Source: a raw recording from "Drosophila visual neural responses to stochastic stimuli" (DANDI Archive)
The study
The authors image neurons of the motion-detection circuit in the optic lobe of living fruit flies by two-photon microscopy during visual stimulation. They alter ion channel expression in single cell types to ask how the timing of excitatory and inhibitory inputs relates to the speed tuning of the direction-selective T4 and T5 cells.

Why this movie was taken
It is one of many recordings in the collection, and was not chosen for what it shows. It is from a female control fly with no manipulation listed (Mi1_GC6f). Mi1 neurons, excitatory medulla inputs to T4, express GCaMP6f, which brightens as calcium rises. One greyscale fluorescence panel, 930 nm excitation. The clip runs from 0 to 59.69 s (195 frames, about 0.31 s apart), each the average of 4 raw frames, so faster changes are blurred. Times assume 13 Hz imaging; the file's series header says 3 Hz, taken to be an error. The session used visual stimuli, but what was shown during this clip, and when, is not stored. Stored frames appear already motion-corrected, which can leave black margins and jumps; bleaching is not corrected. Smoothed by 1 px, fixed contrast, gamma 0.9, enlarged 2x; may be rotated or mirrored. Horizontal stripes or uniform background flicker are probably stray stimulus light. Scale not recorded.

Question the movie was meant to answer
Does GCaMP6f fluorescence in Mi1 neurons of a control fly change over the clip and, if so, where and when?

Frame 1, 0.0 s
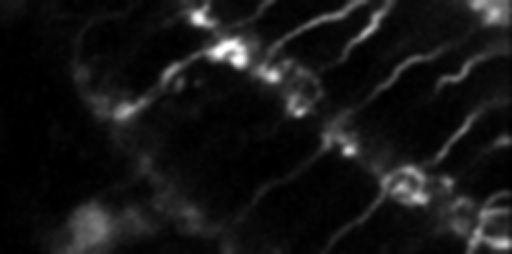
Mi1 neurons are columnar cells of the fly medulla, one per visual column, so together they carry a point-by-point map of the visual scene. From other work, each sends a neurite through the medulla with arbors in layers M1, M5 and M9-10. L1 releases more glutamate onto Mi1 in darkness and less in light, while Mi1 calcium rises with light. This sign inversion depends on inhibitory glutamate and GABA receptors spread over several synapses, because Mi1 keeps its ON response when the glutamate-gated chloride channel is lost only from the postsynaptic cell type [PMC6845231]. Mi1 then excites T4 dendrites in M10, probably with acetylcholine [PMC5435463], and its timing relative to T4's other inputs helps set speed tuning. This control fly gives the unmanipulated calcium signal.

Here several Mi1 cells run roughly parallel, with thin neurites joining a row of compact, knotted or ring-like arbors. Because neurites leave this row on both sides, it is probably M5; the dimmer, hazier band beyond it and the bright patch at the opposite corner may be the other arbor layers, though which is distal is unclear.

GCaMP6f signal is strongest in a few arbors and weaker in their neighbours and in the neurites. That could mean unequal calcium, but also unequal expression, membrane density or focus, so one frame sets a baseline and does not yet show activity.

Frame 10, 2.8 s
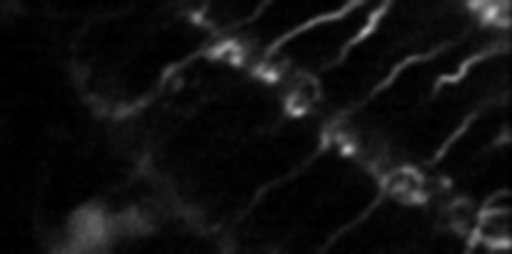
One Mi1 cell lets its calcium fall. Its arbor, the brightest in the row, holds its GCaMP6f signal through 2.2 s and drops to less than half by 2.8 s, and its connected neurite and the swelling at the neurite's far end fade with it. The arbor keeps its shape, so a focus shift is unlikely, and the step is too abrupt for bleaching; its earlier lead over its neighbours was therefore partly calcium, not just expression.

The decline along the whole visible process suggests a cell-wide voltage change. Probably this column's light level dropped: inhibition driven by L1 would return, Mi1 would hyperpolarize, calcium channels would close, and pumps and buffers would clear the rest, with sensor unbinding adding delay. Without stimulus timing, this is a guess.

Other arbors partly share the fall. The knots next along the row and the ring beyond them dip around 1.2 s and recover by 2.2 s. The knots, the large coiled arbor near the field edge and the small arbor at the row's upper end then dim between 2.2 and 2.8 s with the upper cell. Several columns may have darkened together, or a field-wide loss of signal may contribute, but the ring and a sharply bent neurite lose much less, so it cannot explain everything.

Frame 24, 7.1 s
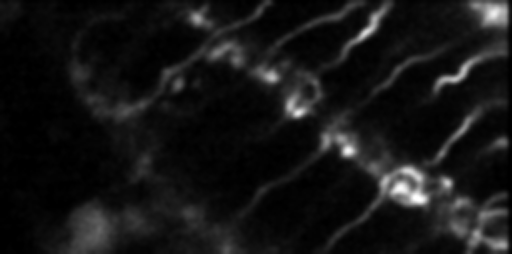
A Mi1 cell raises its calcium abruptly across much of its visible length. Its coiled arbor fluctuates at a lower level, with brief rises near 3.7 and 5.8 s, then climbs about 2.5-fold from 6.5 to 7.1 s, together with a small swelling on its field-edge side, the neurite leaving one side and the one approaching from the other. The shared rise suggests these belong to one cell that depolarizes as a whole. Probably its column became brighter: L1 would release less glutamate, inhibition would lift, and voltage-gated calcium channels would open. The stimulus is unknown.

Other columns keep different schedules. The upper cell finishes emptying by 4.0 s. The next arbor up the row from the coil and the ring beyond it brighten at 3.4 s and ease by 4.3 s; at 4.9 s the first is bright again while the ring is dim. The arbor at the edge of the field is raised from 3.7 to 5.5 s and has faded by 7.1 s. A sharply bent neurite brightens from 3.4 to 4.9 s and mostly stays high. Such staggered changes argue against a field-wide lighting or focus change and fit local visual inputs.

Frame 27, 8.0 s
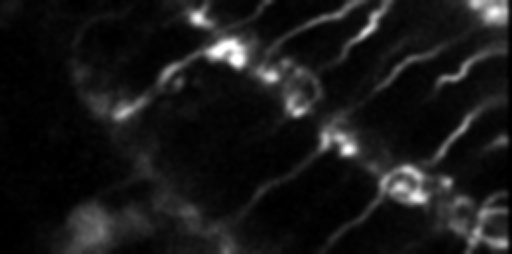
A Mi1 cell near the upper end of the row fills with calcium over about 0.6 to 0.9 s. Its arbor rises slightly at 7.4 s, strongly by 7.7 s, and is the brightest in the row at 8.0 s, while the neurite leaving it and that neurite's far tip follow from 7.7 s. It appears to be the cell that dimmed by 2.8 s; if so, that fall was reversible, which excludes bleaching. GCaMP6f can rise faster than this, so the climb probably reflects continuing calcium entry during maintained or repeated depolarization, perhaps as its column brightened.

The thin neurite crossing beside this arbor dims instead, so it probably belongs to another Mi1 cell. The neighbouring arbor dips at 7.7 s and recovers by 8.0 s, the small arbor at the row's upper end brightens, and the bent neurite declines after 7.4 s. The coiled arbor stays raised, suggesting its depolarization outlasts the onset.

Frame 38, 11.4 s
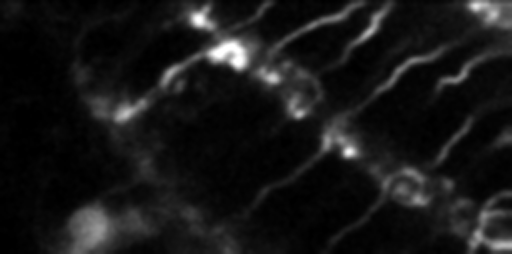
The Mi1 cell with the coiled arbor loses its calcium, partly regains it and loses it again. Its arbor is still high at 8.6 s, falls by 8.9 s, climbs part-way at 10.2 and 10.8 s, and is low at 11.4 s. A brief dip at 10.5 s also appears in the knots and the ring, so it may be field-wide. The coil's edge-side swelling and the neurite nearby follow the same course, which supports their being one cell. The raised state after 7.1 s therefore lasted only about 1.5 s. Each fall probably reflects inhibition returning as the column darkens, with calcium entry stopping and extrusion continuing.

Its neighbour up the row runs on another schedule: it stays high through 9.2 s, is weak from 9.5 to 10.8 s, and recovers partly at 11.1 to 11.4 s together with its neurites, just as the coil falls. Opposite changes in adjacent cells fit local contrast better than a shared brightness or focus change.

The upper arbor stays very bright throughout and is partly saturated, but its unsaturated neurite is, if anything, brighter at 11.1 s than at 8.0 s. The cell therefore seems to sustain its calcium rather than peak and decline, as it would after a simple light step: in other work Mi1 calcium relaxes to a plateau within 2 s of light onset [PMC6845231].

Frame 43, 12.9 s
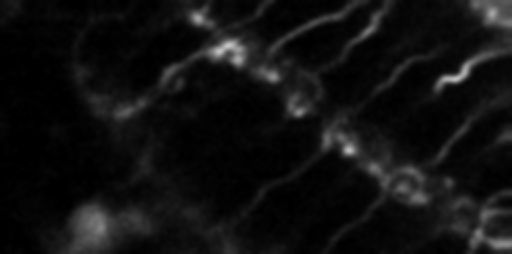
The upper Mi1 cell ends a long high-calcium state that has lasted since about 8 s. Its arbor stays very bright through 12.6 s, then drops sharply by 12.9 s, and its neurite and far tip weaken with it. Probably inhibition returned as the column darkened, closing calcium channels while extrusion continued. The arbor is partly saturated, but the unsaturated neurite and tip show the same course, easing only slightly at 12.6 s before the drop, so the fall really is about this fast.

The small arbor at the row's upper end, the next arbor down and the ring also dim at 12.9 s, the latter two after rising slightly from 11.7 to 12.6 s. Neighbouring columns may therefore have shared a darkening, although a brief shared loss of signal could contribute. It cannot explain everything: the bent neurite jumps to its highest level of the interval at 12.9 s, and a swelling on the up-row side of the coil rises with it by more than half. The coil and its edge-side swelling do not rise with them, so the up-row swelling probably belongs with the bent neurite, as part of a different Mi1 cell.

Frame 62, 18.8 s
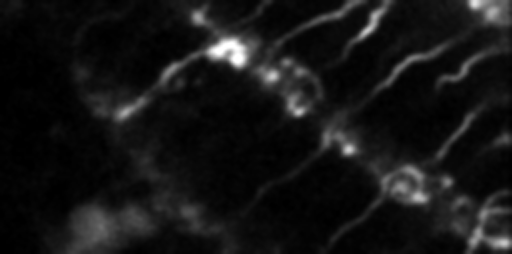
The upper Mi1 cell completes a slow loss of calcium and then refills. Its arbor fades from 12.9 to 14.8 s, stays low through 16.9 s, and is very bright by 17.8 s and still at 18.8 s, with its neurite and far tip rising too. Probably inhibition held the cell hyperpolarized, then lifted as its column brightened, reopening calcium channels. The fall outlasts the sharp step at 12.9 s, as expected if extrusion and sensor unbinding trail channel closure.

The ring cell empties as well: its lobe, arc and thick neurite sink together to a low near 16.0 s and have largely recovered by 18.8 s. The thin crossing neurite is clear while the upper arbor is low and fades as it fills, strengthening the case for a separate cell. The coil is low from 14.2 to 16.0 s and recovers by 16.6 s, just as the bent neurite falls after staying bright to 16.0 s.

The coil has swellings on two sides: the one toward the field edge follows it, while the up-row one stays high and falls with the bent neurite. This again assigns the two swellings to different cells, and the bent neurite's cell is loaded mainly while the upper cell is empty.

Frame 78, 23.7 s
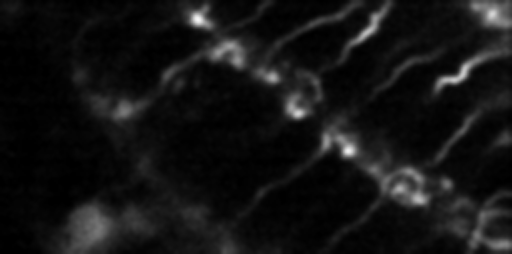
The upper Mi1 cell ends another long high-calcium state. Its arbor stays bright to about 22.8 s, sagging a little near 20.6 s, recovering at 21.5 s and dipping at 22.2 s, then falls steeply from 22.8 to 23.4 s; its unsaturated neurite and far tip follow the same course. The plateau therefore lasted about five seconds, as in the previous cycle. Probably inhibition returned as the column darkened, closing calcium channels while extrusion continued.

As this cell falls, others refill: between 22.8 and 23.7 s the small arbor at the row's upper end and the bent neurite about double, and the ring's lower lobe and outer arc brighten modestly. This exchange fits a light-dark boundary crossing neighbouring columns, but the stimulus is unknown. The dip near 22.2 s is shared by several arbors, so it may include a field-wide component.

The ring may not be one cell. Its knots nearest the upper arbor fade with that arbor as the lobe and arc rise, so processes of two Mi1 cells probably overlap there. The thick neurite reaching toward the ring brightens with the arc, suggesting those two belong together.

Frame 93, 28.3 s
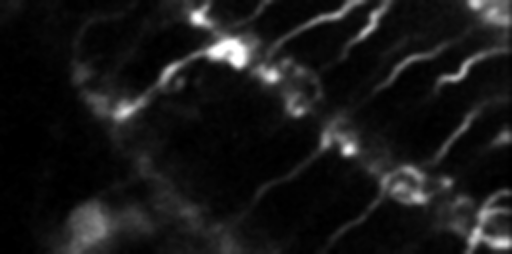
The upper Mi1 cell refills with calcium after about four seconds low. Its arbor stays dim through 27.1 s, is clearly brighter by 27.7 s and very bright by 28.3 s, with its neurite and far tip rising too. Probably its column brightened, lifting inhibition and sustaining calcium entry along the cell.

Other columns peak earlier. The coil's neighbour up the row is high around 25.2 to 25.8 s and falls by 26.8 s, just as the coil, its edge-side swelling and its neurites on both sides reach a peak lasting from 26.5 to 27.1 s; the coil then falls by 27.7 s. The edge arbor is raised from 24.9 s and stays mostly high to 27.4 s. The neighbour peaking before the coil argues against one simple sweep along the row, so a patchier stimulus is plausible.

The coil's up-row swelling and the bent neurite stay high together from 24 to 27.1 s, dipping and recovering in the same frames, and fall as the upper cell fills. They are therefore probably one cell, with timing nearly opposite to the upper one. The ring's lower lobe and thick neurite also move together: both dim by 24.9 s, remain low to 26.2 s and peak at 27.1 s, supporting their proposed link.

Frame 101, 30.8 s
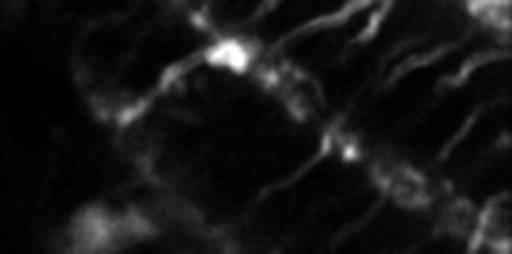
The Mi1 population mostly holds its calcium steady until the end of this interval. The upper cell stays highly loaded from 28.3 s through 30.8 s, along its arbor and its neurite toward the far tip, so its column probably remains bright enough to keep L1 inhibition lifted, although display saturation could hide smaller changes. The other arbors show only modest fluctuations. Several dim together at 28.6 and 30.5 s, which points to a field-wide component rather than separate columnar inputs.

The change at 30.8 s is probably tissue movement, not a calcium response. The coil and the ring's lower lobe lose their fine structure, neurites broaden or appear doubled, and a thin process above the coil's up-row neighbour becomes clearer, while the hazy terminal patch spreads. Calcium clearance would dim these processes without redrawing their outlines; a shift in depth during frame averaging explains both. The apparent dimming of coil and ring therefore cannot be read as hyperpolarization.

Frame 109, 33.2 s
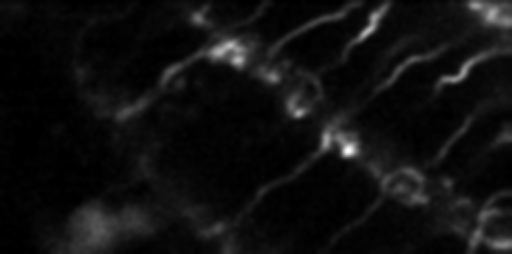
The upper Mi1 cell ends its high-calcium state of about four to five seconds. Its arbor stays very bright through 32.3 s, drops steeply by 32.9 s and eases further by 33.2 s, with its neurite and far tip fading alongside. Probably its column darkened and inhibition returned, closing calcium channels while extrusion cleared the rest. The small arbor at the row's upper end loses more than half its signal over the same period, as do the knots between the upper cell and the ring, together with their curved neurite. The ring's own knots nearest the upper arbor dim too, so neighbouring columns probably shared that change.

Other cells keep their calcium. The ring's lower lobe and thick neurite lose only about a quarter and then hold, and the bent neurite changes little. The coil's up-row neighbour dips at 32.9 s and returns by 33.2 s. With the cells around it dimmer, its neurite is visible as far as a swelling in the hazy band, possibly the same cell's arbor in another layer.

The coil and ring regain their fine structure by 31.1 s, supporting brief movement at 30.8 s. A general dip at 32.0 s and rebound at 32.3 s may be partly field-wide.

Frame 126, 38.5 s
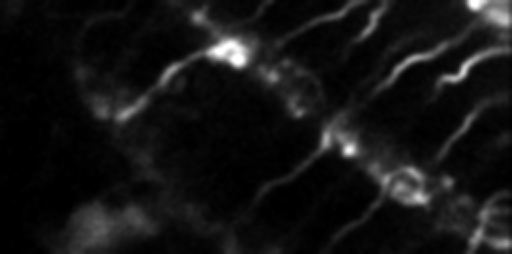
The upper Mi1 cell refills with calcium after about five seconds low, while cells beside it empty. Its arbor is weakest between 36.6 and 37.2 s, still low at 37.5 s and very bright by 38.5 s, with its neurite and far tip rising too. Probably its column brightened, lifting inhibition and reopening calcium channels.

At 34.2 s, during its low phase, several cells load within one frame: the knots between it and the ring with their curved neurite, the coil and its up-row neighbour, and the bent neurite with the coil's up-row swelling. The knots peak at 35.1 s, dip at 36.0 to 36.3 s, rise again at 36.6 s and fade by 38.5 s, with the curved neurite matching throughout. They are probably one cell, separate from the upper one. The ring's lobe, arc and thick neurite also peak near 35.1 s and dim by 36.0 s, again supporting their link. The bent neurite and up-row swelling stay high through that dip, so it is not simply field-wide.

The coil fades from 34.2 s to a low near 37.2 s and recovers with its neurites by 38.5 s. A neurite up-row of the bent one brightens from 37.5 s along with the near part of the corner patch it reaches, probably its other arbor layer.

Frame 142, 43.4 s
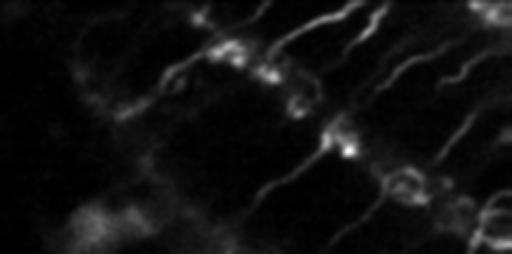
The upper Mi1 cell holds high calcium for another four to five seconds, then empties. Its arbor stays very bright through 42.8 s and is much dimmer by 43.4 s, with its neurite and far tip fading too. Probably its column darkened and inhibition returned. The neurite is not saturated and shows no large earlier decline, so the fall takes well under a second.

The knots between it and the ring, with their curved neurite, brighten by 39.1 s while the upper arbor is full, peak at 42.8 s and remain raised at 43.4 s. This supports their being one separate cell, but shows that the two cells do not simply alternate.

The coil, its edge-side swelling and its neurites peak from 39.1 to 40.0 s and fall sharply by 40.6 s; the bent neurite also declines. The neurite up-row of the bent one falls by 39.4 s, recovers from about 40.6 to 42.8 s and fades again, with its corner patch broadly following, which supports their link. The coil's up-row neighbour and its neurite strengthen to 42.8 s, then ease slightly by 43.4 s. The brightening at 39.1 s and dip at 40.6 to 40.9 s span many processes, so may be partly field-wide.

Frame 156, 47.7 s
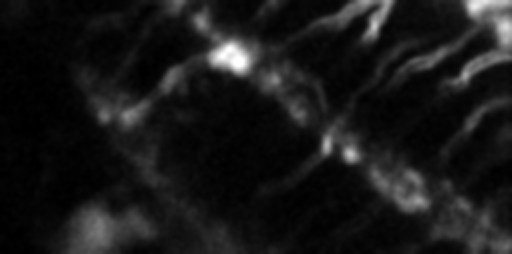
The Mi1 columns trade calcium until about 47.1 s, after which movement probably obscures their activity. The upper cell keeps losing calcium to 44.9 s, as expected if inhibition persists. It then rises abruptly at 46.2 s and stays at a fluctuating intermediate level. Almost every process brightens at 46.2 s, so part of that step may be field-wide, but the upper arbor rises 2.6-fold, more than the others. The coil's up-row neighbour doubles with its neurite in the same frame but falls again by 46.8 s. Meanwhile the ring's lobe and arc peak near 44.6 s with the thick neurite, and a thin process now visible between arc and neurite strengthens their link. The bent neurite dips at 44.9 s and climbs to a peak near 46.2 s, while its up-row neighbour peaks at 44.6 s and is dim by 45.8 s. These opposing courses mean that a field-wide change cannot explain everything.

At 47.7 s, coil and ring lose their fine structure and neurites broaden or double, as at 30.8 s, so the tissue probably shifted. The upper arbor's sudden brightness may include calcium entry, but a depth change could also contribute, and the knots' and lobe's dimming is not reliable evidence of hyperpolarization.

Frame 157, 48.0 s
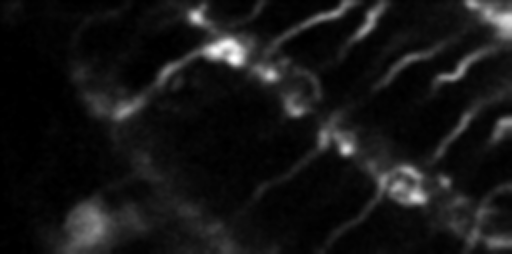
The Mi1 processes come back into register within about 0.3 s, and the coiled cell proves to have loaded with calcium during the movement. The coil, the ring's lobe and the arc regain their fine outlines, the doubled neurites become single thin processes, and the neurite leaving the coil reappears. The knots and lobe brighten as they sharpen, which confirms that their dimming at 47.7 s was not reliable evidence of hyperpolarization. The coil, however, returns nearly twice as bright as in the sharp frame at 47.4 s, before the movement, and its edge-side swelling and neurites are brighter too. Refocusing alone would only restore the old level, so this probably reflects calcium entry.

The upper cell remains highly loaded after its arbor sharpens, and its unsaturated neurite is about half again as bright as before the movement. Its brightness at 47.7 s therefore probably did include calcium entry, perhaps because its column brightened and inhibition lifted.

The arbor and a bent process at the field edge also become distinct, while the corner patch shrinks. A small remaining shift in position or depth could explain both, so neither shows a calcium response.

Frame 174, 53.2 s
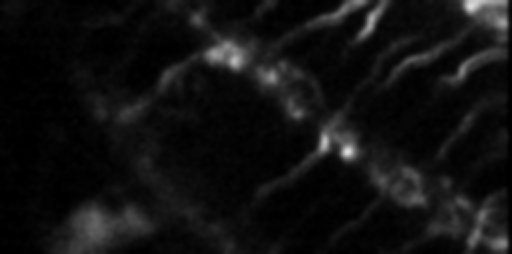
The upper Mi1 cell keeps its calcium for about five seconds, sags in the middle, and then empties, though movement complicates the fall. Its arbor stays highly loaded through 50.2 s, is about a quarter lower at 50.8 s, recovers nearly fully by 52.6 s, then halves by 53.2 s with its neurite and far tip. A brief partial return of inhibition, then a stronger one as the column darkened, could explain this.

From 52.9 to 53.2 s, however, the coil softens, and the small upper arbor and the knots also fade. The thin process above the coil's up-row neighbour emerges, the hazy terminal patch spreads and the corner patch changes, much as at 30.8 s, so a depth shift probably contributes to the shared loss.

Earlier changes are safer to read as calcium. The coil's cell reaches a peak at 48.3 to 48.6 s, nearly repeats it at 49.5 s, and then declines. Its up-row neighbour and that cell's neurite brighten by 48.6 s and stay raised, even at 53.2 s, suggesting continued depolarization. The ring's lobe and the knots weaken to a low at 49.2 s, and the knots recover by 51.4 s. The edge arbor rises to about 51.4 s, then eases.

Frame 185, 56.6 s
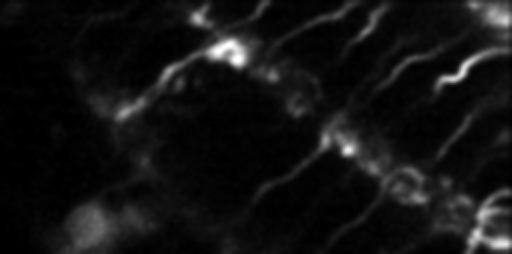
The upper Mi1 cell finishes emptying and then refills. Its arbor sharpens by 53.8 s yet keeps dimming to 54.5 s, so the second step of its fall was at least partly real calcium loss. It recovers partially at 54.8 to 55.4 s, dips at 56.0 s, then becomes very bright at 56.6 s with its neurite, far tip and the small arbor at the row's upper end. Probably L1 inhibition lifted weakly first, then more fully as the column brightened.

The ring's lobe and arc peak earlier, near 54.5 s, together with the thick neurite, and all fade afterward, again supporting one cell. The bent neurite climbs from 53.8 s and stays high to 56.6 s, while the coil's opposing swelling also strengthens, supporting their proposed link. The edge arbor gains calcium too. The coil changes little, so these cells are not simply following a field-wide light change.

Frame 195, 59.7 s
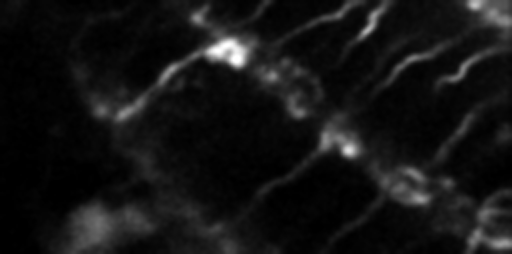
The Mi1 cells near the field edge exchange calcium while the upper cell stays highly loaded to the end. The coil, its edge-side swelling and its neurites strengthen at 58.2 s and stay moderately raised to 59.4 s. Meanwhile the coil's up-row swelling and the bent neurite decline together: both ease from 57.2 to 57.8 s, rebound briefly at 58.2 s and drop by 58.8 s. Their matching course supports their being one cell, which again empties while the upper cell is full. Probably inhibition lifted in the coil's column and returned in theirs. Because many arbors brighten together at 58.2 s, part of that peak may be field-wide.

The neurite up-row of the bent one gains calcium from 59.1 s, and the edge arbor loses it after 58.5 s.

Across the clip, Mi1 calcium rises and falls repeatedly on cell-specific schedules, with a cycle of about 10 s in the upper cell and nearly the opposite timing in the bent neurite's cell. These schedules probably follow local light, though unknown stimulus timing leaves that untested.

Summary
Mi1 cells relay local brightness increases, column by column, to the motion-detecting T4 cells. From other work, light lowers L1's glutamate release and Mi1 calcium rises, through glutamatergic and GABAergic inhibition spread over several synapses [PMC6845231]. In this movie, the upper cell was highly loaded at about 0–2.2, 8.0–12.6, 17.8–22.8, 28.3–32.6, 38.2–42.8, 47.7–52.6 and 56.6–59.7 s, with low or partial states between. Its neurite and far tip followed its arbor. Other cells kept different schedules. The bent neurite and the coil's up-row swelling, probably one cell, were loaded mainly while the upper cell was low. The coiled arbor peaked near 7–8, 26.5–27.1, 39.1–40.0 and 48.3–49.5 s. The ring's lobe and thick neurite peaked together near 3.4, 35.1 and 44.6 s and were lowest near 16 s. Local light changes probably drove these cycles. Brief tissue shifts blurred or displaced processes at 30.8, 47.7 and 53.2 s.

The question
Yes, GCaMP6f fluorescence changes, repeatedly and reversibly. The largest changes are in the upper cell, which passes half-way down at about 2.5, 12.9, 23.0, 33.0, 43.2 and 53.1 s and half-way up at 7.6, 17.4, 27.6, 37.9, 47.4 and 56.4 s. Its arbor varies at least fourfold, and the unsaturated neurite about 2.5-fold. The coil's rise at 7.1 s and its low state at 11.4 s, while the upper arbor stays bright, show that cells change independently. Where and when are therefore answered clearly for strong events, but only partly for weaker ones, because frame-to-frame fluctuations shared by most processes (about 13%) and movement intervene. Why they change is not answered: stimulus timing is missing, and one control fly says nothing about channel manipulation.

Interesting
1. The upper cell cycles every 10 s, with about 5 s loaded and 5 s low, and successive falls are 9.9–10.4 s apart. A component near 10 s also appears in three other control recordings, one from this fly and two from others, with timing that differs between cells. A repeating visual stimulus is therefore more likely than intrinsic modulation; confidence is fairly high, though the period depends on the assumed 13 Hz. The unsaturated neurite stays at a plateau, whereas Mi1 calcium in other work peaks and relaxes within 2 s of a 5 s flash [PMC6845231], so something other than a simple light step, perhaps flicker or motion, may sustain it. The stimulus log would decide.

2. The bent neurite's cell runs nearly opposite to the upper cell, while the coil and the knots between the upper cell and the ring follow neither closely. Opposite light in separate columns, as from a slow or alternating pattern, could explain this, as could lateral inhibition; confidence is moderate for the timing and low for the cause. Receptive-field mapping, then flashing one column while imaging its neighbour, would test it.

3. The ring's knots nearest the upper arbor track the upper cell, not the ring's lobe, so processes of at least two Mi1 cells probably overlap there; confidence is moderate. The knots often fill later than the upper arbor, by about 1 s at 18 and 39 s and more than 2 s after 56.6 s, so they may be a third cell with similar input. Sparse multicolour labelling with volumetric imaging, compared with connectome reconstructions, would decide.

